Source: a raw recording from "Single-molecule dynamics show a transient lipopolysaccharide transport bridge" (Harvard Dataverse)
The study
The authors label one subunit of the machine (LptA, B, C, D or E) in bacteria, inferred to be live Escherichia coli, and film it by TIRF, which lights only the cell side next to the coverslip. These proteins carry LPS from the inner to the outer membrane. Some recordings are made at 0.1 s per frame for tracking, others at 0.5-1.3 s per frame for spot lifetimes.

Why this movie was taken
It is one of several recordings comparing labelled LptB with and without an LPS-synthesis (LpxC) inhibitor; this one is treated (inferred from file names; compound, dose and duration unknown). Grey is LptB, the cytoplasmic ATPase of the inner-membrane complex (subunit inferred from strain numbers; dye unknown). Single panel, 30.7 µm wide, 0.080 µm per pixel, no cell outlines. 150 frames, 0.50 s apart, 0-74.8 s: the start of a 200 s recording. No stimulus during filming. The crop was chosen as spot-rich, smoothed, background-subtracted and shown at fixed contrast; the brightest objects saturate. No bleach or drift correction. Spots may also vanish by bleaching, blinking or leaving the lit zone; some may be dye stuck to the glass. Brightness and spot counts are not comparable between movies.

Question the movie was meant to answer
How do LptB spots behave, and how long do they last, when LPS synthesis is inhibited, compared with untreated cells?

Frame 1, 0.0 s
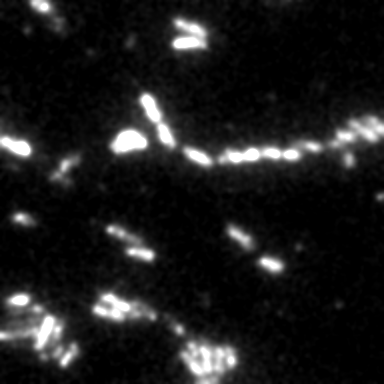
LptB is the ATPase that powers LPS export. In work on *E. coli*, two LptB subunits sit beneath LptF and LptG in the inner membrane, and their ATP hydrolysis drives LPS out of that membrane through LptC onto a bridge of LptA, which leads to LptD/E in the outer membrane. A complex docked to a bridge should be held nearly still, while an undocked one should diffuse within the inner membrane. LpxC catalyses the committed step of lipid A synthesis, so inhibiting it should starve the machine of cargo. The recording asks whether LptB then stays anchored, and for how long.

At the start, LptB is abundant at the coverslip-facing side of many short rods, roughly 2 µm long, lying singly, end to end in a chain, or packed side by side. The signal fills most bodies as merged patches, so many molecules overlap and few can be counted individually; dimmer rods resolve into beads that may be one or a few complexes. Cells differ greatly in brightness, probably through labelling, LptB content or closeness to the glass. The saturated mass beside the chain could be clumped or damaged cells. One frame cannot separate anchored from mobile LptB, nor reveal an inhibitor effect.

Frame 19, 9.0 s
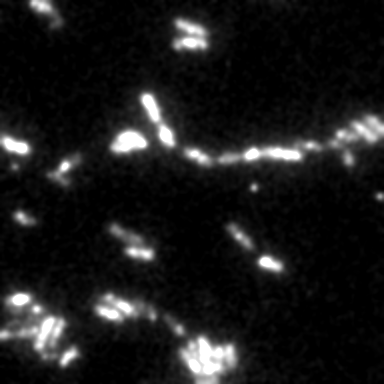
Much of the LptB now looks mobile rather than fixed: inside rods that themselves stay put, its pattern rearranges between samples 1.5 s apart. In the upper rod of the lone end-to-end pair, LptB fills the body at first, is strongest at one end at 6.0 s, and by 7.5 s is a dimmer streak with a central bead. This is too fast for growth or protein turnover. It fits diffusion in the inner membrane: at the 0.13 µm²/s measured for another *E. coli* inner-membrane protein, TatA [PMC4276291], a complex would wander about 0.6 µm along the cell in 1.5 s. Idle complexes without a stable bridge could behave this way.

Some cells also lose signal. The longer rod of the central-left pair loses a bright focus at its outer end by 2.5 s, and one chain cell shows a compact spot until about 4.5 s, then mostly a faint smear; bleaching, release or departure from the lit zone could each explain these. A spot appearing beside the chain by 7.5 s and holding still lies outside any visible rod, so it is probably dye or protein on the glass, and stillness alone does not prove a docked complex.

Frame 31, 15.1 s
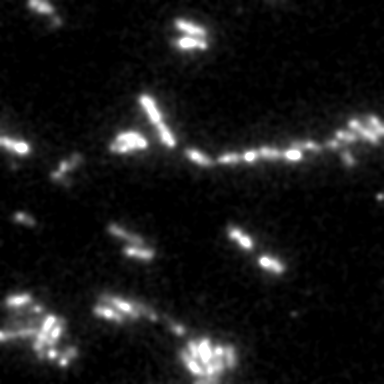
LptB keeps redistributing within cells that do not move, and one cell now regains signal, which bleaching cannot do. In the upper rod of the lone pair, LptB stays a dim streak until about 13 s, brightens toward the middle at 14.1 s, then resolves into two foci at 15.1 s, when many other cells look dimmer. Labelled complexes probably diffused round the membrane into the lit zone, although dye recovering from a dark state would look similar.

Elsewhere, LptB in one bright chain cell contracts from a body-long patch to a focus at one end, while the neighbouring cell's focus keeps its place. Such persistence could mark complexes held on a bridge, or simply steady exchange among many molecules. The saturated mass also dims enough to show internal structure, consistent with gradual bleaching.

The spot outside the cells was gone by 10.0 s, so it was probably transiently adsorbed or bleached dye; its disappearance says nothing about LptB lifetime.

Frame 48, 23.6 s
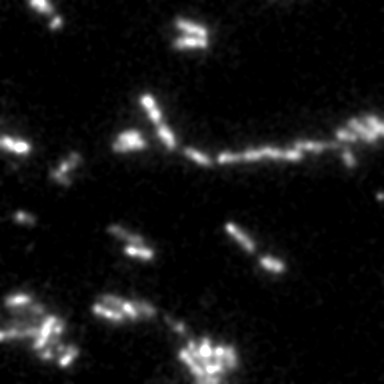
LptB's brightest foci prove impermanent, and their loss leaves signal behind in the cell. In the chain, the focus at one cell's end fades by about 20 s. The neighbour's holds its place until 22.1 s, then merges into an even streak by 23.6 s. Complexes may have left a bridge and dispersed in the inner membrane, but bleaching of a few dyes over a mobile pool would look alike, so this is not yet a docking lifetime.

In the upper rod of the lone pair, LptB's two foci blur into a dim patch at 18.1 s; a focus then appears at the outer pole by 19.1 s and persists to 23.6 s. This mix of rapid rearrangement and several-second persistence fits mobile complexes that sometimes pause, though chance overlap remains possible.

A spot outside the cells fades and reappears in the same place at 20.6 s, so glass-bound dye probably blinks. That strengthens blinking as an alternative for regained signal inside cells.

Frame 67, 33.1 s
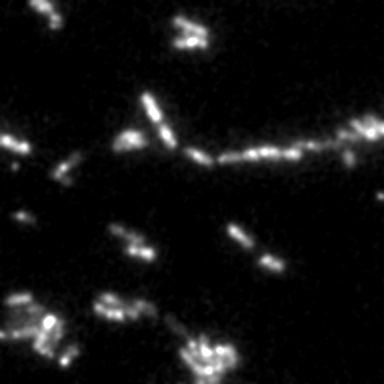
LptB seems to exist in two states here, concentrated in brief foci and spread through the cell, and a sparsely labelled rod next to the large packed cluster shows both with less overlap. At 23.6 and 25.1 s it carries one focus on a faint body-long streak; by 26.6 s only the streak remains. The streak probably comes from complexes diffusing along the inner membrane, and the focus from one or a few held briefly, perhaps on a bridge. Its abrupt loss fits release, but also bleaching or blinking.

In the smaller packed group nearby, LptB's central focus is lost by 28.1 s. Another lights an adjoining cell from 29.1 to 31.6 s, is absent at 32.1 s and is back by 33.1 s, so repeated visits or blinking fit better than one continuous stay. A solitary spot on the far side of the field, outside any visible rod, stays steady meanwhile, so a focus shift is a poor explanation.

In the chain, a focus re-forms by about 28 s at the place where one dispersed around 23 s, and holds to 33.1 s. LptB's outer-pole focus in the lone pair's upper rod persists until 28.1 s, about 9 s in all, and weakens by 30.1 s. Overlapping molecules could prolong either, so neither is a single-complex lifetime.

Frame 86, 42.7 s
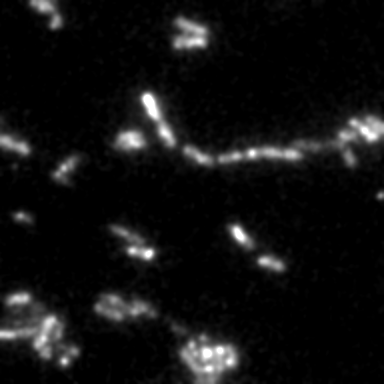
LptB shows both mobile and held behaviour here. In a chain cell, a bright focus slides about 0.9 µm along the body between 34.1 and 35.6 s and has spread by 36.1 s. That is close to what free diffusion in the inner membrane predicts, although two sites brightening in turn would look similar. In the cluster at lower left, a focus holds its place through 36.1 s, weakens over the next few seconds and is gone by 41.2 s, leaving an even streak along its cell. Stepwise loss from several overlapping complexes, by release or bleaching, would explain the slow fade.

Other LptB barely moves at all. The short rod of the central-left pair has carried a focus at its inner end since the start, about 43 s, staying within roughly 0.05 µm, while the second focus beside it waxes and wanes. A small isolated rod likewise keeps one focus in place throughout, and the chain's re-formed focus has held for about 14 s. Complexes may be docked at these sites, or mobile ones may keep visiting them; dye stuck beneath a cell is also possible.

In the lone pair's upper rod, LptB dims at 38.2 s but forms a bright focus by 42.7 s, so its signal is again recoverable.

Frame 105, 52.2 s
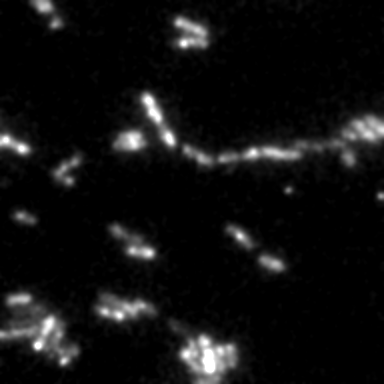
LptB keeps rearranging while total signal holds up in most cells, so bleaching has not emptied the visible pool. In the lone pair's upper rod, the bright focus broadens toward the outer pole at 44.2 s, and signal then favours the inner half at 45.7 s. A focus near midcell at 47.2 s blurs by 49.2 s, sharpens at 50.7 s, dims at 51.2 s and is clear again by 52.2 s, always near the same place. This suits mobile complexes that pause or overlap repeatedly.

Elsewhere LptB is held. In the chain, a focus in place since about 28 s fades out at 50.7-51.2 s and is back at the same spot by 51.7 s. So brief a gap, with return to one place, fits a blinking dye on a held complex; a new arrival at a fixed site is also possible. The short rod of the central-left pair still has LptB at the same two sites, the inner one since the start, about 52 s. Its other focus weakens at 45-47 s and recovers by 48-49 s, as repeated occupancy or blinking would.

The large packed cluster reshuffles its foci and brightens slightly between 42.7 and 52.2 s, so molecules probably return to its lit side. Spots flashing outside cells at 49.2 and 52.2 s are probably adsorbed dye or protein.

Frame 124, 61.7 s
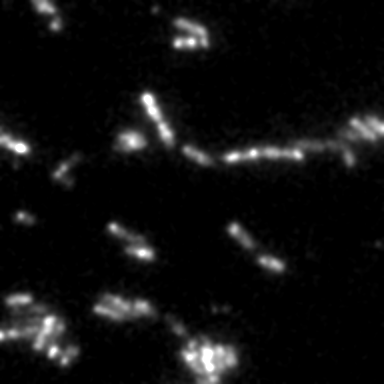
LptB's longest-held site in the central-left pair empties here, so long residence is not permanent. In the short rod, the inner focus, present since the start, remains until 55.2 s and is gone by 57.2 s, and the whole rod is dim at 58.7 s. LptB then concentrates again at 60.2 s, between the two old positions, and stays near there at 61.7 s. The recovery rules out bleaching alone as the cause of the dimming; mobile complexes probably regrouped or paused at a new place, although dye blinking could contribute. The chain's focus and the small isolated rod's focus stay put meanwhile.

A solitary spot outside any visible rod, steady since the start, vanishes in a single step at about 55 s, as one dye bleaching would. A single dye can therefore shine for nearly a minute here, so foci that end within seconds are not easily put down to bleaching alone.

In the packed group, several of LptB's foci flatten at 55.2 s without emptying their cells. In the lone pair's upper rod, LptB gathers at the outer pole by 58.7 s and is still there at 61.7 s. It occupied that pole earlier, so complexes may favour it, but two visits could be chance.

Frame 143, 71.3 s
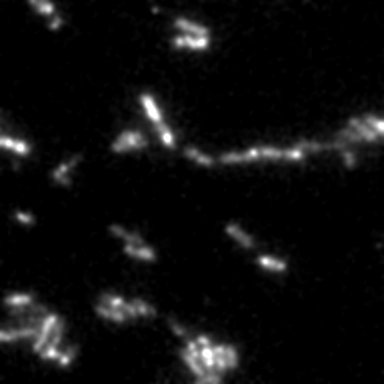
LptB's newest foci last only seconds before their signal spreads out again. In the short rod of the central-left pair, the regrouped focus stays bright through 64.8 s, weakens by 66.3 s and is an even streak by 69.8 s, roughly 6-8 s after it appeared. Signal remains in the cell, so complexes probably left the site and rejoined the mobile inner-membrane pool, although bleaching of a few dyes over that pool would look similar. In the packed group, LptB brightens in one cell at 68.3 s, an adjoining one at 69.8 s and another at 71.3 s. These are more likely brief pauses or chance overlaps in separate cells than stable docking.

A held population sits alongside these. The chain's focus stays at one site throughout, and the small isolated rod keeps its steady focus while a second lights beside it at about 69-71 s.

In the lone pair, LptB at the upper rod's outer pole shifts about 0.3 µm inward by 63-64 s and then spreads into a dim streak, while the lower rod gains a focus at its inner end by 68.3 s. These opposite changes argue against uneven focus or illumination across the field.

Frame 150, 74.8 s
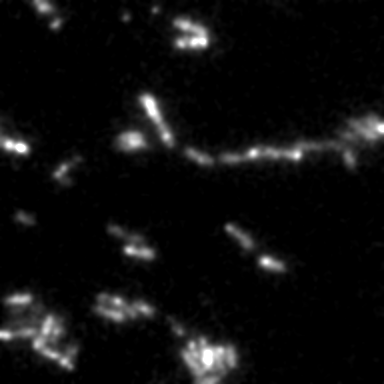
LptB is still divided between held foci and a spread, shifting pool when this excerpt ends. In the chain, two foci hold their places, one of them at a site occupied almost continuously since about 28 s. In the bright rod leading into the chain, the focus nearest the next cell stays strong through 73.3 s, then weakens by 74.8 s. A small isolated rod has lost its second, transient focus by about 72.3 s but keeps its main one, which has stayed in place since the start until it drops in the very last frame. Its brightness has been level since about 16 s and close to that of a lone dye, so it may be one labelled molecule; the final drop could be bleaching, release or a blink.

The short rod of the central-left pair, which had become an even streak, regains a focus by 73.8 s at its inner end, where one was held until about 56 s. In the lone pair's upper rod, faint LptB signal gathers again at the outer pole around 73.3-74.3 s, which modestly supports repeated visits there.

LptB can therefore still be held for tens of seconds in treated cells, but crowding, blinking and possible dye on the glass prevent reading these as docking times.

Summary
LptB powers extraction of LPS from the inner membrane. A complex docked on an LptA bridge should stay nearly still, while an undocked one should diffuse. From 0 to 75 s the rods kept their places while LptB rearranged inside them, within about 1.5 s in places (6.0-7.5 s); one focus appeared to slide about 0.9 µm along a chain cell (34.1-35.6 s), close to ordinary inner-membrane diffusion. Most LptB alternated between body-long streaks and foci lasting seconds, as in the lone pair's upper rod (two foci at 15.1 s, an outer-pole focus from about 19 to 28 s, a bright focus at 42.7 s). A few foci were held far longer: at the inner end of the central-left pair's short rod from 0 to about 56 s, in a small isolated rod from 0 to 74.3 s, and at one chain site from about 28 s to the end with a 1 s gap at 51 s. Total signal fell by about half, fastest in the first 30 s and most strongly in the saturated mass beside the chain, but most cells still carried LptB at 74.8 s.

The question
Partly. In treated cells, LptB divides into a spread pool that is probably mobile, foci ending within seconds, and a few held for tens of seconds. A focus leaving a streak behind (25.1-26.6 s, 64.8-69.8 s) fits release into the membrane, and recovery (14.1-15.1 s, 60.2 s) shows that signal loss is not always bleaching. A lone spot outside the cells stayed steady for 55 s and vanished in one step, so a dye can outlast most foci. Two untreated recordings look different: their LptB is mostly discrete puncta, and at similar grey levels local brightness fluctuates roughly two to four times more than in this and three other treated recordings. That is what a shift from held to spread LptB would give, but denser labelling of treated cells would also smooth the signal. Simple tracking of foci showed no consistent lifetime difference between the two conditions, so shortened residence is not shown. A shift is plausible: in other work an LpxC inhibitor led *E. coli* to degrade LptA and LptD, suggesting that the machine disassembles [PMC8727689]. Fewer bridges, not only missing cargo, could free LptB.

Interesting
1. A small isolated rod keeps one LptB focus within about 0.05 µm for 74 s, at nearly constant, single-dye-like brightness from about 16 s, while a second focus comes and goes. Some bridges may survive the inhibitor, or the dye may be stuck to the glass beneath the cell. The immobility is clear, the cause is not. Test: repeat with LptD or LptA in a second colour, and after depleting LptA.

2. A chain site holds LptB from 0 to about 23 s, disperses, is occupied again from about 28 s, and loses its focus briefly at 51 s before it returns to the same place. A lasting bridge could recapture complexes there, the dye could blink, or neighbouring cell ends could overlap. Confidence in the recurrence is high, in the cause low. Test: add cell outlines and measure blinking in fixed cells.

3. LptB returns to the outer pole of the lone pair's upper rod (about 19-28, 58.7-62 and 73.3-74.8 s). Bridges may form there preferentially, or a curved pole may project more membrane into the lit zone. Weakly anchored membrane proteins can also gather in mobile foci without any bridge [PMC4276291]. Confidence is low. Test: map tracks from many cells against a membrane dye.

